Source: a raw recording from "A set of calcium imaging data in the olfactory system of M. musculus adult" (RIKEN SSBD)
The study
In vivo two-photon GCaMP calcium imaging (Olympus FV1000) of the adult mouse olfactory system, from sensory neurons to mitral/tufted cells. The collection compares activity during nasal airflow (natural breathing, artificial sniffing or continuous flow) and during odors at several dilutions.

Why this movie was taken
It is one of many odor recordings, not chosen for what it shows. It films mitral/tufted cells (dendrites in glomeruli, inferred) expressing GCaMP3 (brighter when calcium rises) in a living, tracheotomized mouse. Odor: guaiacol 1:1000 (inferred from the file label), given for 12 s; onset about 55 s is inferred, not recorded. Artificial sniffing, one cycle per 0.6 s (inferred). Both panels show the same 489 x 24 µm strip, 0.66 µm per movie pixel. Top: fluorescence in gray, fixed contrast, gamma 0.8, lightly smoothed. Bottom: dF/F against the mean of 48-53 s, 4 µm blur, detector offset not subtracted: black no change, red +30%, yellow +80%, white +150% or more, blue -25%, cyan -50%. 255 frames, 0.110 s apart, each the mean of 3 scans, covering 48.0-75.9 s of an 81 s recording. No motion or bleaching correction.

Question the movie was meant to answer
Does calcium signal along the strip change around the odor period, where and when, and does it vary with the sniff cycle?

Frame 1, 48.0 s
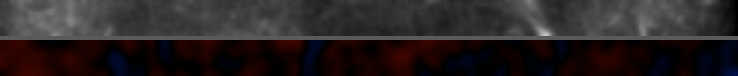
Mitral and tufted cells are the output neurons of the olfactory bulb. Each typically sends one apical dendrite into a single glomerulus, where its tuft receives glutamate from the axons of sensory neurons that share one odorant receptor, while periglomerular and short-axon cells adjust that drive. Spikes and synaptic input let calcium into the tuft, and GCaMP3 brightens as it binds that calcium, lagging and smoothing fast events.

The strip probably crosses several glomeruli: broad patches of fine-textured GCaMP3 signal, likely intermingled tufts, are separated by dimmer neuropil, and a brighter oblique process looks like a dendrite passing through the plane. Glomerular borders cannot be drawn with confidence from one frame.

Because the mouse is tracheotomized, an artificial sniff draws air through the nose independently of breathing. Airflow alone can pace these cells in other recordings, through mechanosensitive sensory neurons or residual odor. Guaiacol should add receptor-specific drive to some glomeruli and perhaps inhibit others.

About 7 s before the inferred odor onset, the cells are near their resting level: dF/F shows only weak, patchy departures in both directions, with no glomerulus-sized patch strongly active. Those departures could be sniff-related activity, noise or slight tissue movement; a single frame cannot separate them.

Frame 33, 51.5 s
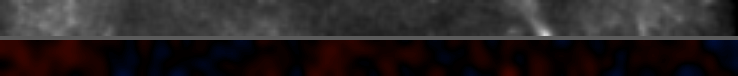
The mitral and tufted cells rest, but each artificial sniff already seems to pace them weakly. GCaMP3 in the dim territory beside the tuft-rich patch rises and falls by about 5% every 0.6 s, the oblique dendrite by about 6%, and the patch beyond the dendrite by about 3%, all nearly in step. The middle neuropil barely moves. No patch holds a lasting rise or fall, as expected several seconds before the inferred odor onset.

Clean airflow can do this in other work: sensory neurons follow the air rhythm without odor, at least partly through mechanosensation [PMC7378796], and some superficial tufted cells respond to inhaled clean air [PMC6597857]. A small rhythmic movement in depth could add to it, because the dendrite brightens in place without any clear sideways shift.

The tuft-rich patch is less regular. It sits a few percent below rest from about 48.2 to 48.9 s, when its neighbour peaks, and recovers by 49.0 s; elsewhere its peaks often follow the neighbour's by about a tenth of a second. That suggests a later sniff phase on top of a slow drift, rather than one isolated tissue shift.

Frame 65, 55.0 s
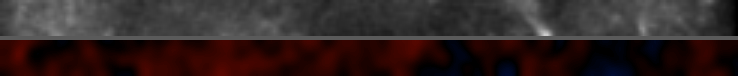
The mitral and tufted cells are still near rest, with weak sniff-paced swings continuing, but tufts in the dim middle neuropil are becoming slightly more active. From about 52.7 s GCaMP3 there climbs to roughly 5-10% above baseline and is still about 6-9% up at 54.9-55.0 s, while the average over each sniff stays at rest in the neighbouring territory and in the patch beyond the dendrite. The rise is confined to one stretch of about 80 µm, so spontaneous local activity is likelier than a general change of focus. Because it starts before the inferred onset, it is not evidence of guaiacol input unless odor arrived earlier than assumed.

The tuft-rich patch makes slower swings of its own, lying about 4-7% below rest for much of 52.9-53.6 and 54.2-54.9 s, with a brief recovery between. These are longer than one sniff and are not shared by its neighbour, which keeps cycling every 0.6 s. Slow local activity or slight tissue movement could cause them.

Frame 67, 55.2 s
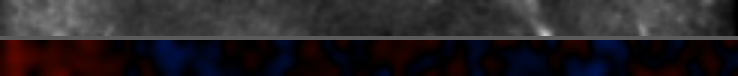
The tissue reaches the low point of another weak sniff cycle just as odor is expected. GCaMP3 in the territory beside the tuft-rich patch slips from about 6% above rest at 55.0 s to just below rest by 55.2 s, and the oblique dendrite falls likewise. The same swing has repeated every 0.6 s since the recording began, so it needs no special event.

The dim middle neuropil also loses its shallow rise, going from about 6% to 1% in 0.2 s. That is faster than its own small sniff swing, so its weak local activity has probably paused; the fall is not too quick for GCaMP3, whose signal halves in about 0.2 s after brief spike trains in slices [PMC3465963].

The tuft-rich patch instead sits about 5-8% above rest, having risen from its last low. The step is no larger than its earlier swings. Nothing yet shows guaiacol driving a glomerulus.

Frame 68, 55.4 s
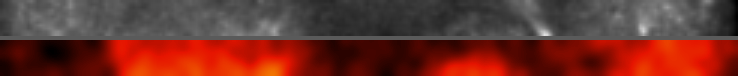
Three separate groups of mitral and tufted tufts have now raised their calcium together, probably the first guaiacol-driven response. Within one 0.11 s step GCaMP3 climbs from baseline to about 30%, nearer 40% in spots, in the territory beside the tuft-rich patch, in a smaller patch before the oblique dendrite and in the patch beyond it. The patches span roughly 50 to 120 µm. Mouse glomeruli have a median effective diameter of about 78 µm [PMC12686850], so the smaller two could each be one glomerulus and the widest probably holds more than one.

The timing matches the inferred odor onset and falls where the next sniff's rise was due, so that sniff probably carried guaiacol to sensory neurons whose glutamate release is depolarizing these tufts. The tuft-rich patch hardly changes, staying about 5-10% above rest, and the middle neuropil rises by only about 7%, so the drive looks glomerulus-selective.

Movement is a poor explanation: the dendrite stays put, and the rises are several times larger than the resting swings, without matching losses beside them. Whether the response lasts or follows each sniff remains open.

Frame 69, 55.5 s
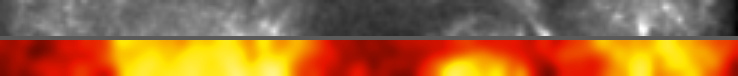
The guaiacol-timed response is building steeply: in one 0.11 s step, the three active tuft groups go from about 30% to roughly 70-80% above baseline, with spots near 95%. Such a climb suggests that glutamate release and mitral/tufted spiking are still adding calcium faster than the cells clear it, with GCaMP3's own lag stretching the rise. The groups strengthen within nearly the same borders, and fine processes in the patch beyond the oblique dendrite brighten in place, supporting neural activation over movement.

The tuft-rich patch, nearly at rest a moment ago, now reaches about 20-30%, and the middle neuropil also rises to about 20%. My earlier picture of selective drive should therefore become a graded one: strong in three territories, weaker and slightly later in the tuft-rich one. That patch may receive weaker receptor input, but out-of-focus light from active neighbours could contribute, especially in the dim middle. No region shows inhibition. The rise still lies within a single sniff period, so it cannot yet show whether odor drive pulses with each sniff as the weak resting activity did.

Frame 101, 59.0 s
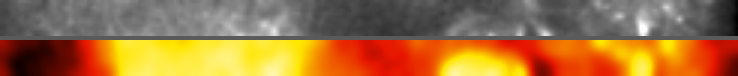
Guaiacol now drives the tufts as a train of pulses, one per artificial sniff, riding on a sustained rise. The first peak comes at 55.6 s, calcium falls back by 55.9 s, and higher peaks follow at about 56.2, 56.8, 57.4 s and onward every 0.6 s. In the wide territory GCaMP3 swings between about 75-90% and 130%, touching 150% in spots, and the small patch before the dendrite does nearly the same. Each inhalation probably releases a fresh burst of glutamate, while calcium does not clear fully before the next.

The patch beyond the dendrite pulses too but fades soonest: averaged over a sniff, it drops from about 100% near 56.3 s to 70% by 59.0 s, while the other two lose less than 10 points. Sensory adaptation or presynaptic inhibition could act more strongly there.

The tuft-rich patch also follows the sniffs, between about 10-20% and 25-40%. Its low of 10% at 58.9-59.0 s is one trough, since it rebounds with every inhalation. The middle neuropil climbs slowly to about 40% with only small pulses.

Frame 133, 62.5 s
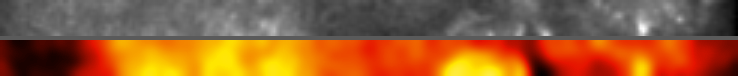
Every sniff keeps renewing the guaiacol response, so its envelope weakens only slowly. The wide territory still swings each 0.6 s between about 70% and 115-120% above rest; its average over a sniff slips only from about 100% to 95%, and the small patch before the dendrite matches it. The patch beyond the oblique dendrite loses more, from about 70% to 50% on average, though its brightest process stays prominent. In GCaMP2 mice, habituation of glomerular responses after prolonged odor was traced mainly to the sensory neurons in the nose [PMC4585128]; the unequal fading here suggests that adaptation or presynaptic inhibition differs between glomeruli.

The tuft-rich patch pulses as well, between about 10-20% and 25-35%, with some sniffs stronger than others. It repeatedly falls low and recovers within one inhalation cycle, so it is weakly driven rather than silenced.

The middle neuropil behaves differently. It drifts between about 40% and 55% over a second or more and shows little of the sniff rhythm, as expected for slow or prolonged input and not for simple stray light from its strongly pulsing neighbour.

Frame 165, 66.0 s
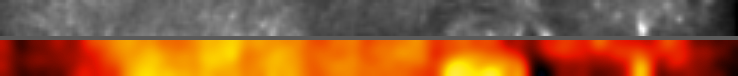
Sniff-paced guaiacol input is holding the responding tufts in a slowly fading, pulsing plateau about 10 s after the inferred onset. The wide territory swings between about 60-75% and 105-115%, and the small patch before the dendrite between about 65-80% and 100-110%; both averages slip together toward 85%. The patch beyond the dendrite is down to about 30-60%, so it is the one that adapts differently.

These pulses are probably neural. The wide territory's swing, as a share of its total fluorescence, is more than twice its resting value, whereas the oblique dendrite's share has hardly changed since before odor. A constant rhythmic movement would not single out the driven tufts in that way.

The dendrite rises by about 15-25% with each sniff, less than its flanks, and returns nearly to baseline at each trough. Its contrast above the tissue on its far side is no greater than at rest, and lower along its upper part. It probably belongs to a cell that guaiacol does not excite; mild inhibition is possible. The tuft-rich patch keeps pulsing at about 10-35%.

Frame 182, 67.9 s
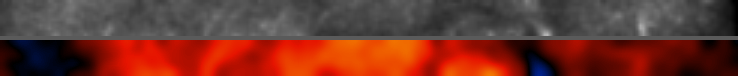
Guaiacol drive remains sniff-paced to its end, then collapses near the inferred odor end at about 67 s. The wide territory and the small patch before the oblique dendrite peak together at about 105% at 66.3 and again at 66.9-67.0 s, with troughs near 60-70% at 66.1, 66.7 and 67.3 s. The next pulse, at 67.4-67.5 s, reaches only about 70%, and by 67.9 s both are near 30%, as expected once inhalations stop bringing odor. The signal halves in about 0.3 s, which fits GCaMP3 clearing calcium, whose half-decay was about 0.2 s in slices [PMC3465963]; movement is not needed.

Across the odor period the territories do not peak exactly together: the patch beyond the dendrite follows the wide territory by about 40 ms and the tuft-rich patch by about 60 ms. Different sensory drive, or inhibition shaping each glomerulus, could set these phases.

The middle neuropil barely follows the pulses and remains near 40-55%, so it is not simply stray light. The slight dips below rest in the tuft-rich patch and beside the dendrite are too small and local to show inhibition.

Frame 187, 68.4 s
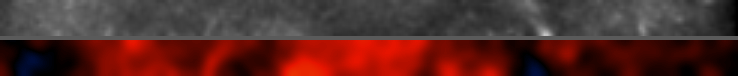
The responding tufts are shutting down after guaiacol. GCaMP3 in the wide territory falls from about 30% to 15% above rest, and the small patch before the dendrite halves from about 35% to 17%. With odor-driven glutamate release probably ending, the cells clear calcium; this loss over half a second is compatible with GCaMP3 decay, so movement is not needed to explain it.

The fall is uneven: both territories and the patch beyond the dendrite hold or rise slightly at 68.0-68.1 s, about 0.6 s after the last weak pulse, then drop faster. That matches a small final pulse at the sniff's own timing. In other recordings, small transients just after odor were put down to odorant not yet cleared from the nose [PMC6597857].

The middle neuropil drops from about 45% to 25% yet is now the most active region, perhaps reflecting slower-clearing or separately driven processes.

The dendrite dips to rest at 67.9 s, rises to about 15% and falls again by 68.4 s, following the sniff cycle it kept throughout. The tuft-rich patch stays within a few percent of rest, so neither shows steady inhibition.

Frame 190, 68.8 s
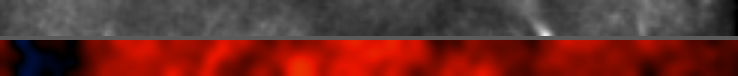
The decline after guaiacol pauses as another sniff arrives: most tufts slightly regain calcium instead of continuing toward rest. GCaMP3 in the wide territory edges up from about 15% to 22% above baseline, the patch beyond the oblique dendrite recovers from about 7% to 15%, and the middle neuropil stays near 27%.

The rise at 68.7-68.8 s comes about 0.6 s after the previous small peak, so airflow, perhaps still carrying residual odor, is probably adding a weak pulse. The dendrite joins in, from just below rest at 68.5 s to about 15% at 68.8 s, as it has done with every sniff since before the odor. Because its swing has stayed the same whether or not guaiacol was present, it reflects airflow-paced calcium in that cell or a small rhythmic shift in depth, and such a shift could contribute a little to the broader rise.

The tuft-rich patch stays within a few percent of rest, with a small stretch just below it. It made dips of similar size before the odor, so they give no sign of lingering inhibition.

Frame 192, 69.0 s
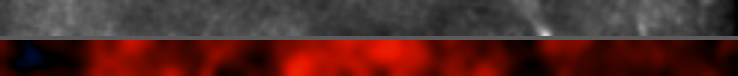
The tufts resume clearing calcium as the sniff-paced pulse ends. GCaMP3 in the wide territory slips from about 22% to a patchy 13% above rest, with a thin oblique process inside it fading last, and the patch beyond the oblique dendrite drops from about 15% to 8%. The small rise and this fall complete one more 0.6 s cycle, continuing the rhythm seen throughout the odor, now much weaker. The dendrite's band falls back toward baseline with the rest.

The middle neuropil hardly joins the fall. It stays near 25%, up to 30% in spots, across roughly 100 µm, with fairly distinct edges against its neighbours, so it may be a separate glomerulus whose tufts clear calcium more slowly or keep receiving weak input. Lingering out-of-focus light from the wide territory is unlikely, since that source is now weaker.

The tuft-rich patch remains within a few percent of rest, so inhibition stays unproven.

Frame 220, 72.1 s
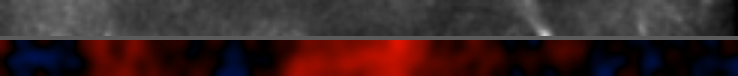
The mitral and tufted tufts in the middle neuropil produce a separate burst of calcium while the guaiacol-driven groups return toward rest. GCaMP3 there climbs from about 25% to nearly 50% above baseline at 69.4-69.5 s, dips, peaks again near 40% at 70.0 s, then falls back to about 25% by 70.3 s and lingers near 20-25% to 72.1 s.

Slow clearance cannot produce a renewed rise, so this region is probably a separately driven glomerulus, strengthening my last suggestion. Its sharp borders and quiet neighbours argue against movement or stray light. Coming about 2.5 s after the inferred odor end, the burst could be spontaneous, a release from inhibition or a delayed off-response; one event cannot decide. It does not repeat with the sniff.

The neighbours, by contrast, still follow the sniff every 0.6 s. The wide territory cycles by about 4% as its average settles from 17% to 8% above rest, the patch beyond the dendrite by a similar amount, and the dendrite by about 9%. Dips to or just below rest beyond the dendrite at 72.1 s are troughs of this cycle, not a sign of after-inhibition or bleaching.

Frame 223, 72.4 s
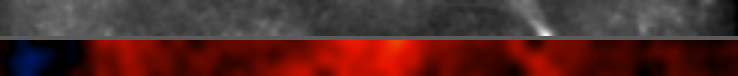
A sniff-paced pulse brightens the wide territory, the patch beyond the oblique dendrite and the dendrite itself over about 0.3 s; this is not a renewed guaiacol response. GCaMP3 rises from about 4% to 13% above rest in the wide territory, from just under baseline to about 7% beyond the dendrite, and from about 3% to 19% along the dendrite. Rises of this size have recurred every 0.6 s in these places since the odor response ended, and weaker ones preceded it, so airflow is the likely pacemaker.

The dendrite's brightening stays in register with its outline, beside a near-baseline spot on its flank. Airflow-paced calcium in that cell could do this, and so could a small rhythmic shift in depth; one colour of fluorescence cannot separate them. The dips beyond the dendrite reverse within the cycle, so they were troughs, not inhibition.

The middle neuropil climbs from about 21% to 27%. Its share of the sniff rhythm has been tiny, so this may be partly its own activity. The tuft-rich patch stays a few percent below rest.

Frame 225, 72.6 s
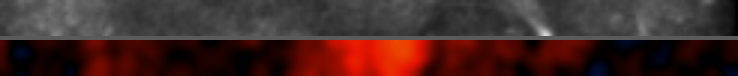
The mitral and tufted tufts in the middle neuropil keep gaining calcium while the rest of the strip enters the low phase of its sniff cycle, so this region is again acting on its own. GCaMP3 there climbs from about 27% to 31% above rest within 0.2 s, nearer 40% in spots, and holds a sharp edge toward the dendrite side. Over the same time the wide territory fades from 13% to 4%, and the patch beyond the oblique dendrite returns to baseline, with small spots just below it.

The middle tufts therefore depart from the cycle their neighbours follow. This suggests real local activity, perhaps a second, weaker burst about 3 s after the first, arising spontaneously or from a delayed rebound.

The dendrite loses most of its rise in step with the surrounding signal, as it has in each 0.6 s cycle. The tuft-rich patch's dip shrinks to small spots, giving no support for lasting inhibition.

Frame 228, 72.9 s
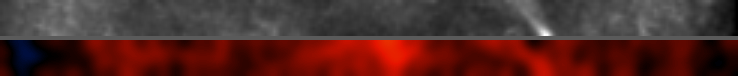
The middle tufts' second calcium burst ends while the next sniff-paced pulse brightens the surrounding tissue. GCaMP3 in the middle neuropil reaches about 33% above rest at 72.7 s, near 40% in spots, then falls to about 24% by 72.9 s, and its sharp edges blur as its neighbours rise. This weaker, shorter repeat of the earlier burst supports intermittent local drive, though its cause remains unknown.

The other territories pass through a low at 72.7 s: the wide territory then recovers from about 4% to 12%, the patch beyond the dendrite from just below rest to 8%, and the dendrite from 3% to 19%. The peak follows the one at 72.4 s by about 0.6 s, so the airflow rhythm persists about 6 s after odor. The dendrite's strong share is either its own airflow-paced calcium or a small shift in depth carrying the same rhythm.

The tuft-rich patch dips by a few percent at 72.7 s and recovers again, so it too fluctuates rather than showing steady inhibition.

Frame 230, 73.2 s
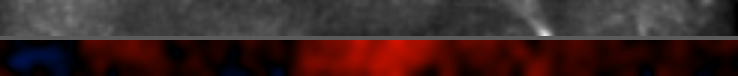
The sniff-paced pulse fades again, completing another 0.6 s cycle in all but the middle tufts. GCaMP3 in the wide territory falls within about 0.2 s from 12% to 4% above rest, with spots just below rest near the middle region. The patch beyond the oblique dendrite slips from about 9% to 3%, and the dendrite from 19% to about 10%. Falls of this speed are within GCaMP3's reach, since faster ones followed each sniff during the odor.

Weak airflow-driven input can explain the neighbours; the dendrite's larger swing may include rhythmic displacement.

The middle neuropil settles near 20%, its level between bursts, probably reflecting weak ongoing drive. Its edges sharpen simply because its neighbours dim, so I should not have read sharp edges alone as a sign of a local burst. The tuft-rich patch's dip widens again, without establishing inhibition.

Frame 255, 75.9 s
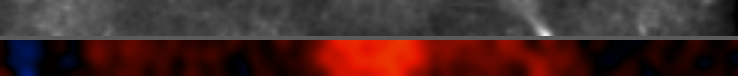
The tufts in the middle neuropil produce a third calcium burst, about 7 s after the inferred odor end, while the guaiacol-driven groups stay near rest. GCaMP3 there climbs from about 20% to nearly 50% above baseline at 73.9 s, with spots near 60%, holds near 35% until 74.9 s, falls to about 20% by 75.3 s, and is rising again at 75.9 s. The burst fills about 60-70 µm with steep borders, a plausible single glomerulus.

Bursts near 69.5-70, 72.7 and 74 s are irregular and far slower than the sniff, so they probably reflect intermittent network excitation or a prolonged after-effect of the odor. This recurrence makes the single delayed off-response I considered earlier less likely.

Movement does not explain it, because the neighbours keep their own 0.6 s cycle throughout: the wide territory by about 4%, the patch beyond the dendrite by about 3%, and the dendrite between rest and about 18%. The middle rises and falls independently of them. The brightening elsewhere at 75.4-75.5 s, after lows near 75.0 s, is one such airflow-paced cycle. The tuft-rich patch's below-rest area fluctuates without establishing inhibition.

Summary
Mitral and tufted cells gather odor input in glomeruli, where sensory axons release glutamate onto their tufts and local interneurons adjust it; GCaMP3 reports the resulting calcium with a lag. From 48 to 55 s the cells stayed near rest, already swinging weakly (about 5% in the wide territory) with each 0.6 s artificial sniff. At 55.4 s, close to the inferred guaiacol onset, three tuft groups rose together: a wide territory, a small patch before the oblique dendrite and a patch beyond it. They reached roughly 70-80% above rest at 55.5 s and peaked near 56.2-56.8 s, touching 150% in places. About 20 sniff-locked pulses followed, the wide territory swinging by 45-60 percentage points in each. By 66 s the average over a sniff had fallen by about a quarter in the first two groups but by more than half in the patch beyond the dendrite. The tuft-rich patch pulsed weakly around 20%. The response collapsed from about 67.4 s and was near rest by 72 s, while the middle neuropil stayed active and produced separate bursts until the movie ended.

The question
Yes, on each count. Calcium changes around the odor period: 55.4-55.5 s show the onset in three territories, 56.0-67.0 s the response, and 67.4-68.4 s the shutdown. Three repeat guaiacol trials gave nearly the same map, onset and size. The odor times are inferred, so latency is uncertain, and there is no blank trial, although airflow alone before the odor produced only small swings. Calcium also varies with the sniff: the wide territory has a strong 0.60 s rhythm before, during and after odor, rising from about 5% to 12% of its fluorescence during guaiacol. The dendrite's share hardly changed between rest and odor, so constant movement cannot explain the growth; movement may still contribute to the weak resting and dendritic swings. The patch beyond the dendrite peaked about 40 ms, and the tuft-rich patch about 60 ms, after the wide territory, in all four trials. No region showed convincing inhibition.

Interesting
1. The middle neuropil rose to about 40-50% during odor with little sniff rhythm, stayed 20-25% above rest afterward and burst near 69.5-70, 72.7 and 74 s. In three repeats it also stayed about 18-31% above rest, with slow fluctuations, so a prolonged odor after-effect is likelier than chance. I am fairly sure the activity is local and moderately sure it follows the odor. Glutamate input that outlasts odor occurs in some glomeruli [PMC8059884]; imaging it here, with blank trials, would test this.

2. The patch beyond the dendrite sagged by 59 s, whereas the small patch and the wide territory declined slowly and alike. I am confident of the difference, not its cause. Adaptation in the nose is one candidate [PMC4585128], presynaptic inhibition another. Imaging sensory terminals, varying concentration and blocking GABA-B receptors would help.

3. The oblique dendrite pulsed with the sniff before, during and after odor but rose less than its flanks, so it may serve a glomerulus paced by airflow and not excited by guaiacol. Confidence is low to moderate, because rhythmic movement in depth could mimic its pulses and stray light could mask inhibition. A z-stack and a calcium-insensitive marker would test this.

